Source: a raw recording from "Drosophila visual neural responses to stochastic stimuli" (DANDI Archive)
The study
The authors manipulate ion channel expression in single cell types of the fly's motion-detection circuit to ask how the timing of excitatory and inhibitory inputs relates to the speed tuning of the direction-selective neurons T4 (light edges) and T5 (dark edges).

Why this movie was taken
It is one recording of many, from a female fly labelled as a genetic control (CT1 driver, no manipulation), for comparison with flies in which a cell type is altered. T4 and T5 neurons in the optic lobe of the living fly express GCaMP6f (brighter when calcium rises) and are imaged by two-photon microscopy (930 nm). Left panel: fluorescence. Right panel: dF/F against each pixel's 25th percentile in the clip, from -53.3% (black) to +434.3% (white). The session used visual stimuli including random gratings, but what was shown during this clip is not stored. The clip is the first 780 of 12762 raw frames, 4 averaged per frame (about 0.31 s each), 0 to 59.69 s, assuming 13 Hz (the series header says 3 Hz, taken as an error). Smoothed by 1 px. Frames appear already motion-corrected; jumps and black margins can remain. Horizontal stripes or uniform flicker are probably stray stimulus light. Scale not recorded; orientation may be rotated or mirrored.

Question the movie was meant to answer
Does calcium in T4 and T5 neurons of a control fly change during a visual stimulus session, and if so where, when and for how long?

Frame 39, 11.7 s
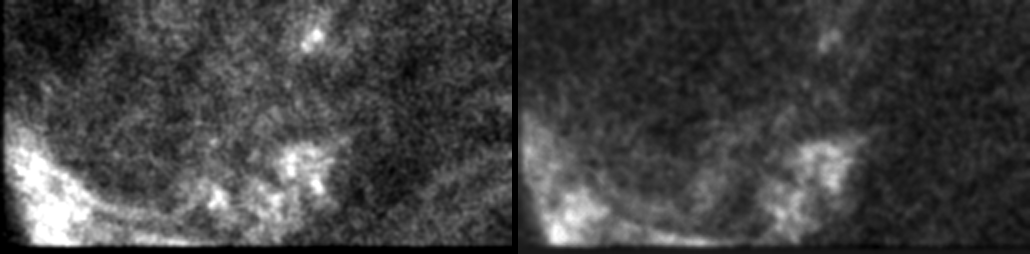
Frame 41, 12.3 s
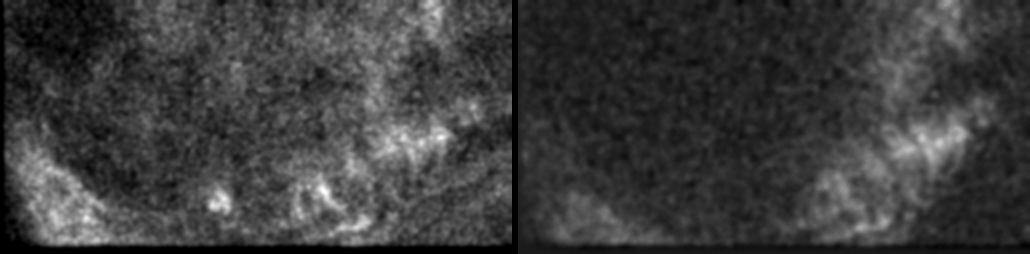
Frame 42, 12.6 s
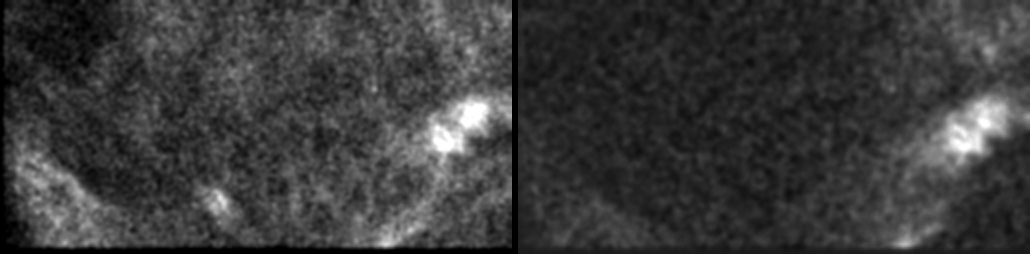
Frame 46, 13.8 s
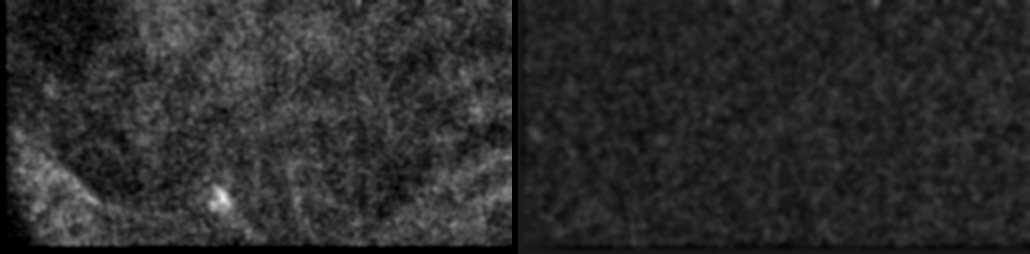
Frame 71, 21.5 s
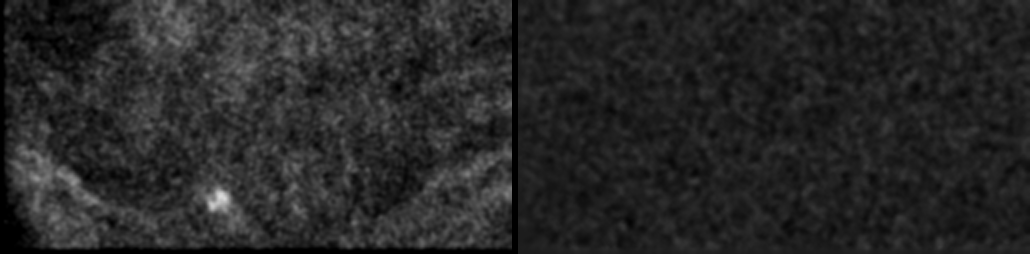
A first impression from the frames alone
Opposite directions seem to run in parallel but offset strips of neuropil. Frames: at comparable distances along the path, the inward profiles (32.6, 32.9, 33.2 s) lie deeper than the outward ones (12.3, 12.6 s), which lie closer to the bands. The separation is clearest at the far end and shrinks toward the marginal spot. The weak fronts seem to keep to their partner's strip: 23.7 s lies with the first wave, 45.8 s with the third. Established knowledge: T4/T5 subtypes send axons to separate lobula plate layers by direction. Inference: the strips may be two such layers, so layer offset and reversal would support each other. The notes describe the reversal but not this offset. A depth shift could mimic it.

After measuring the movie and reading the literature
Opposite motion waves use separate fly brain layers
In a living fly's motion-vision tissue, activity sweeping one way and activity sweeping the other way run in two neighbouring strips, which fits the textbook layering of these cells by preferred direction; four of five other flies showed it too.

Three tests cannot be run: there is no counterstain, no recorded orientation and no stimulus log. What the strips are is therefore inferred; that they exist is seen.

T4 and T5 cells signal the direction of visual motion. Their subtypes send axons to separate lobula plate layers according to preferred direction (stated). The first reader saw that calcium waves crossing the neuropil in opposite directions ran in offset strips and suggested two such layers.

The offset is real. In 4 of 4 episodes the strip expected for that direction was brighter, 2.3 to 4.8 times. The strips were drawn from the two strong waves, so the two weak ones are the independent test. Averaged profiles peak about 45 px apart, measured vertically. The weak waves are patchy: 5 of 11 and 3 of 11 positions missed their strip. Peak times show opposite travel. The supposed shrinking toward the marginal spot is not supported, since the gap persists until x=300.

Processing is an unlikely source. Single frames, without projection over time, put the ridge at +2 to +8.5 px in five outward frames and -33 to -47 px in seven inward ones. Averaging four raw frames blurs a front along its path and would not set two fronts apart (inference). The spot moved by 2-3 px at most in the wave frames checked, though a dark corner drifted up to 4 px. Focus was judged only from spot sharpness, which overlapped. The excerpt is the first minute of about sixteen, with only two episodes per direction, so stability over the session is untested.

In 4 of 5 other flies, as in this one, the direction map from one pair of waves predicted that from the other beyond a shift null. A control pairing of same-direction waves was significant in none of six. The CT1 knockdown fly failed (p=0.167) and its activity was ordered the other way up. It is one animal of unrecorded orientation, so this is not evidence for a knockdown effect. Travel had the expected sign in 22 of 24 fits. These counts cover six flies, not the dataset.

Adjacent lobula plate layers are the best explanation, most likely 1 and 2. The lower-left region, equal for both directions, may be mixed-subtype tissue. Coupling of edge polarity with direction cannot be excluded.

The result is ordinary. Direction-specific sublayers of T4/T5 terminals were already imaged in PMC5047565, and PMC8769539 used GCaMP6f and moving edges. The source paper could not be opened, so whether it plots this is unknown. Nothing new remains beyond a check that most of these recordings contain layered, direction-selective terminals.

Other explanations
1. Tissue or focus shift: about 0.03. Against: spot shift of 2-3 px versus 45 px, overlapping spot sharpness, same strips in the weak waves, repeat in 4 other flies. For: z was not measured directly, and distant tissue was checked only at a corner that drifted up to 4 px. 
2. Edge polarity (T4 versus T5, medulla versus lobula dendrites): about 0.03. Dendritic layers mix direction subtypes (established knowledge). Polarity is unknown, so direction and polarity could in principle be coupled; not testable here. 
3. The same tissue seen at another elevation because the stimulus was placed differently: about 0.02. It would not by itself give opposite preference at one position along the path; stimulus not stored. 
4. Display scaling, noise, shared baseline or projection: below 0.01. Single-frame ridges show the gap, and the control pairing that shares the same baseline was significant in 0 of 6 flies.

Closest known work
Nearest: PMC5047565 (opened passages), two-photon GCaMP5 imaging in which motion in the four cardinal directions activates specific sublayers of T4/T5 terminals. Same: neighbouring bands per direction. Different: gratings with known directions, not travelling fronts. 
PMC8769539 (opened passages): GCaMP6f in T4/T5 terminals, moving ON and OFF edges, layers A-D, retinotopic. Different: population tuning and six subtypes. 
PMC5582866 (opened passages): states layer 1 front-to-back, 2 back-to-front, 3 up, 4 down, citing Maisak et al. 2013. 
PMC6361130, PMC5997761 (abstracts only): subtypes project to one of four layers. 
Left as new: only that these deposited recordings show it; no new biology.

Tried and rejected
Whole-field peak-map correlations did not separate same-direction from opposite-direction pairs (main: B-D 0.49 against B-C 0.25 and D-F 0.37), because bright regions answering both directions dominate. The first, looser shift test passed all six flies; the stricter one, requiring active pixels in both maps, rejected 15982239, so that fly is no longer counted. Right-band registration failed during waves. Column ridges of the weak outward wave at x=330-375 and 420 fall on noise or the lower border and were not used. Earlier travel fits included r=-0.04 for the first inward wave in 15982837, -0.38 and -0.34 for the weak outward wave in 15982917 and 15982239; with regions defined by the other pair these became -0.50, -0.12 and -0.32. Sign agreement in 15982239 was 0.60, and 0.51 for its outward pixels. Convergence toward the spot was tested and not supported.

